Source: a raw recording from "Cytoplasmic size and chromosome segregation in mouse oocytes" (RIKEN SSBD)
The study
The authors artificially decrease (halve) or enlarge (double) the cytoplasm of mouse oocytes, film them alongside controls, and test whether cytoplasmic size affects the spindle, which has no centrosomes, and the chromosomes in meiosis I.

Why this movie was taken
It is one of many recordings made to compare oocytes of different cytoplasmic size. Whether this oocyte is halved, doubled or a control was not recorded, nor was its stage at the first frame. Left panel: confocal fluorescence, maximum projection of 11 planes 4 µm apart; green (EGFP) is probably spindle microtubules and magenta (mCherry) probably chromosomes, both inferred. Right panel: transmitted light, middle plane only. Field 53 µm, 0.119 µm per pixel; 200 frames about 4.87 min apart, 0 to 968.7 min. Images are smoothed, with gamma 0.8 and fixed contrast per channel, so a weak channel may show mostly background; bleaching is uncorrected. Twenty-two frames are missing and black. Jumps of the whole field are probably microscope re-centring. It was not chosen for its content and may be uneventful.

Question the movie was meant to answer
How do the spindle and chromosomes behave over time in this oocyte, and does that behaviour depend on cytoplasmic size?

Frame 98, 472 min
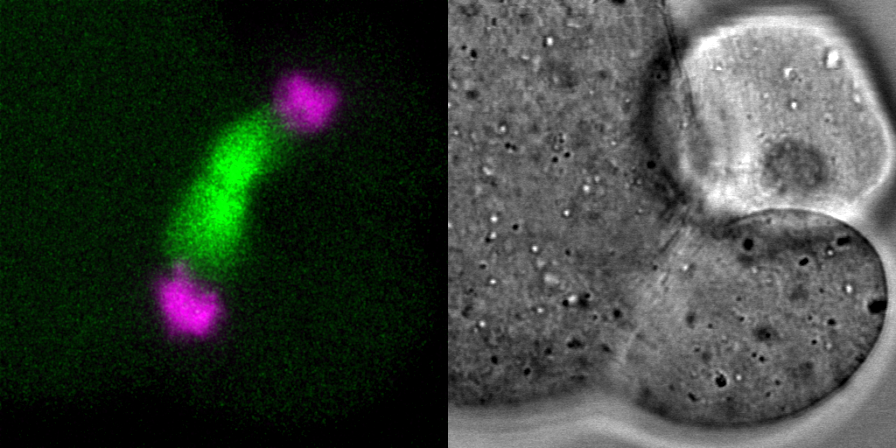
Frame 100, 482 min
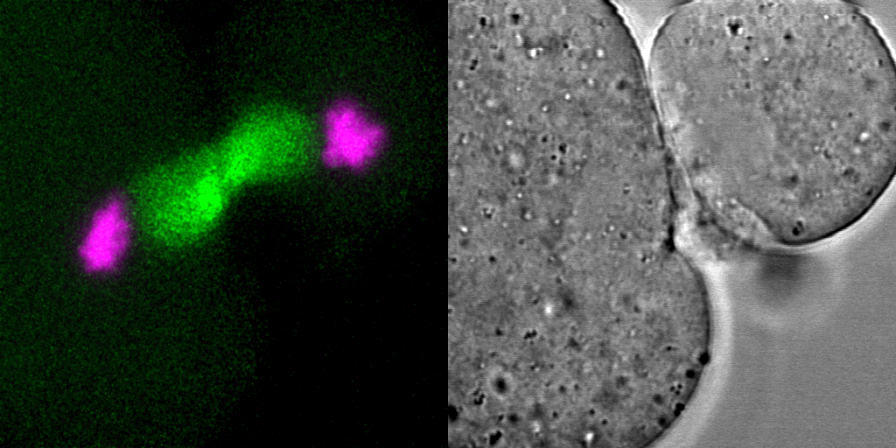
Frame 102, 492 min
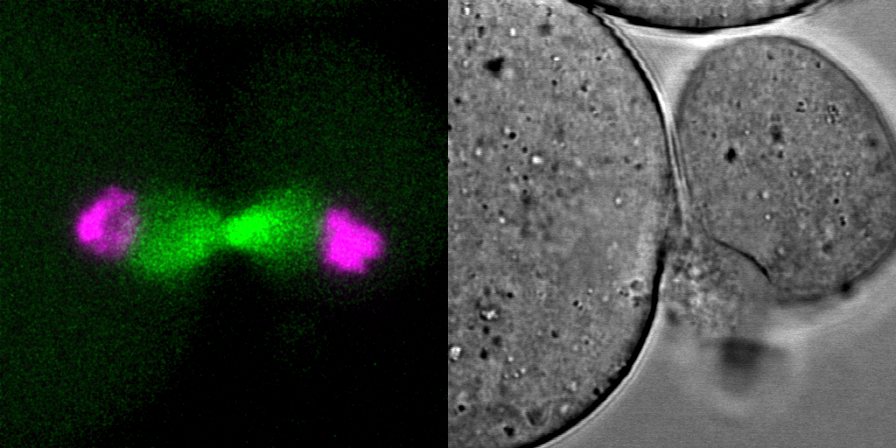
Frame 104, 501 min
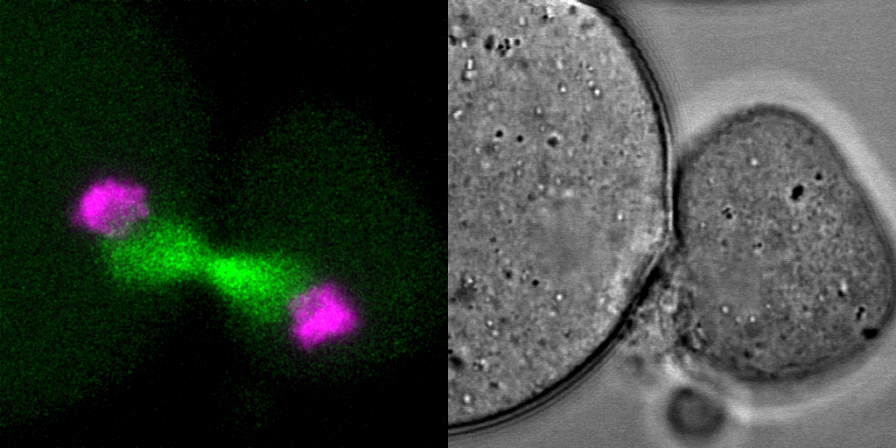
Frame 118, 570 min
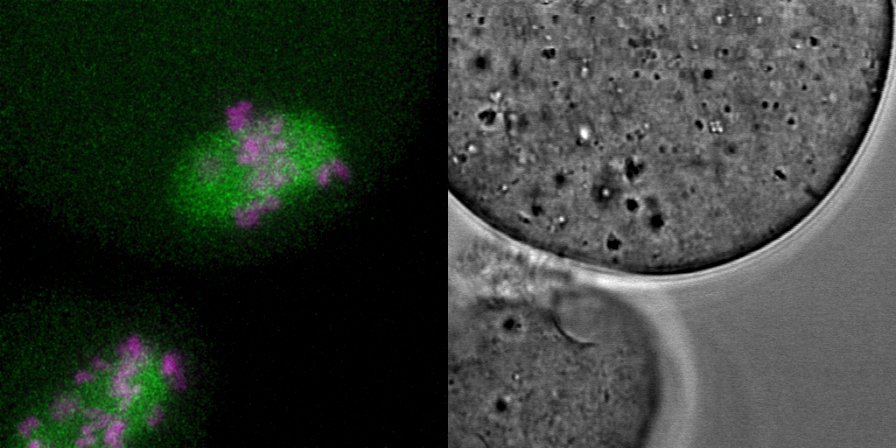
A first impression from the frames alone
The last bridge microtubules vanish as both chromosome sets enter the next M phase. The notes record a thread at 516 min, a broken signal with fraying of both sets at 521 min, and separate chromosomes on new spindles in both cells by 531 min. The coincidence suggests that renewed CDK1 activity may dismantle the central spindle, so loss of bridge signal need not be ESCRT-type abscission. Two cells of very different volume also switch together, as if the trigger was shared before they became isolated or cytoplasm was still continuous. The timing is seen; the mechanism is inference.

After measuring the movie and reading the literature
Division bridge dissolves as meiosis II begins
In four of four mouse oocytes, the microtubule bridge to the newly formed polar body disappears within about 10-20 minutes of the oocyte's chromosomes loosening and a new spindle forming; published work already points to the cell-cycle cause, which these movies do not test.

What cannot be tested comes first. No movie has a CDK1 sensor, an inhibitor, a membrane or midbody marker, or a continuity test. The cause of bridge loss, the moment of abscission and any shared trigger are therefore untested. The count is four oocytes.

The observation is real. In the main movie a thread is present at 516 min and broken at 521, and by 531 min new spindles carry separate chromosomes in both cells. Neck signal falls from 145 to 58 to 4 at 506, 516 and 521 min. Two frames are missing in this window. Both half-spindles fade as well, by about 38% and 29% by 521 min in an unmasked window, while green per side later recovers. This looks like microtubules redistributing to new spindles, though the neck empties fastest.

The other three movies show the same succession, so the coincidence holds in four of four. In those three, oocyte chromosomes loosen visibly while the bridge remains. The main movie goes partly the other way: most neck signal is lost before most chromosome spreading. Neck half-loss also precedes half-loosening by 26 min there and 13 min in L12, partly because the waist constricts. The coincidence belongs to the final disappearance, not to the whole decline.

The simultaneity of the two cells is weaker. Chromosome sets match within about 3 min by mean signal in the main movie. In two of two scorable others the polar-body set looks later, but the lag ranges from 2 to 23 min with threshold and even reverses at one. Microtubule timing differs by 7 min or less between cells in three of three, with the order depending on the measure. A link to polar-body size was not established.

Artefacts: a maximum projection can make spindle green overlap chromosomes and spreading depends on orientation, so 'green on chromosomes' and area are approximate. Fixed contrast clips early green, and gamma was undone only by assumption. Projection does not create the break, since it would tend to fill a gap, but a faint remnant could escape.

The nearest paper opened, PMC4662447, says most Mastl-null oocytes, whose CDK1 fails to rise after meiosis I, keep central spindle microtubules between oocyte and polar body; PP2A is also raised in them. PMC10654508 suggests abscission follows the metaphase II spindle. The first reader's mechanism is therefore plausible and already supported elsewhere. What remains new is only the live order of events in four oocytes. The source paper itself was unavailable.

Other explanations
1. Local severing or ESCRT abscission as main cause, about 15%. For: last signal is lost at the narrow neck; in the main movie the neck falls faster than the half-spindles. Against: both half-spindles decline too; PMC10654508 reports midbody arms and CHMP4B persisting at metaphase II and suggests abscission after that spindle is established. No membrane marker, so a cut added to dissolution is not excluded. 2. Apparent loss from thinness, focus or bleaching, about 10%: green elsewhere in the same frames stays bright and the projection spans 11 planes, but a thin remnant below detection is possible. With gain 5, L12 shows cytoplasmic green touching near the neck at frame 115 but no clear thread. 3. Two-cell timing: shared trigger through an open bridge, common clock inherited at division, or chance; these movies cannot separate them and I give no preference. Microtubule timing: unmasked window half-times oocyte/polar body are 518/524 (main), 563/569 (L12), 671/678 min (2013_12_19_L13), polar body later by about 5-7 min in 3 of 3. Green on chromosomes gives the opposite order, polar body earlier by about 5, 4 and 1 min.

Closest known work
PMC4662447 (opened), mini-review by the authors of the Mastl knockout (original J Cell Biol 2014 paper not reached). Same: CDK1 rise and PP2A suppression after meiosis I drive meiosis II entry, and without them most oocytes keep central spindle microtubules between oocyte and polar body. Differs: knockout phenotype, not live timing of normal loss. PMC10654508 (opened), oocyte midbody cap. Same: telophase I ball-and-socket midzone, resembling the curved gap in L12 and 2013_12_19_L13; abscission suggested after the metaphase II spindle. Differs: midbody arms persist at metaphase II in fixed eggs, whereas bulk signal vanishes here as the spindle forms. PMC4418673 (opened): direct entry into meiosis II; flavopiridol in late meiosis I gives a nucleus after polar body extrusion; no bridge timing in passages read. PMC6706241 (not opened; abstract only): undegraded B-type cyclins in anaphase block mitotic exit in Drosophila and human cells. Left as new: only the live frame-by-frame order in 4 oocytes, and a tentative polar-body lag in 2.

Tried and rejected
Lag of 21-25 min, from my first draft, withdrawn as a firm number. Threshold sweep of mean chromosome signal at 80, 70, 60, 55, 50%: main -0.7, -0.1, 2.5, 2.0, 1.5 min; L12 9.1, 14.6, 22.0, 22.6, 22.3; 2013_12_19_L13 2.2, 3.7, 22.2, 22.4, -25.1 (the last because the oocyte set hovers near 50%). By area (1.3, 1.5, 1.7, 2 times minimum): main -10.5, 1.6, 1.8, 2.6; L12 3.1, 5.4, 9.4, 0; 2013_12_19_L13 -3.8, 22.6, 17.3, 7.6. By radius of gyration at 1.3, 1.5, 1.7, 2: main -0.4, -0.9, -1.7, -19.0; L12 3.6, 12.3, 14.8, 16.5; 2013_12_19_L13 11.3, 26.1, 20.9, not reached. By 95th percentile: main about 5 min throughout; L12 18-42; 2013_12_19_L13 8-26, but about -6 and -5 at the two lowest thresholds. Polar-body size: segmentation merges oocyte and polar body in L12 and in 2013_12_19_L13 except one frame at one threshold (378 µm², inscribed radius 8.0 µm; main movie 503-620 µm², 10.1-12.7 µm at the same threshold). A size link is therefore not established. Automatic measures in 2013_12_19_L24 rejected: both clusters fall in the oocyte (separation about 4-11 µm). First script failed. Two guessed ids for the Mastl paper failed.

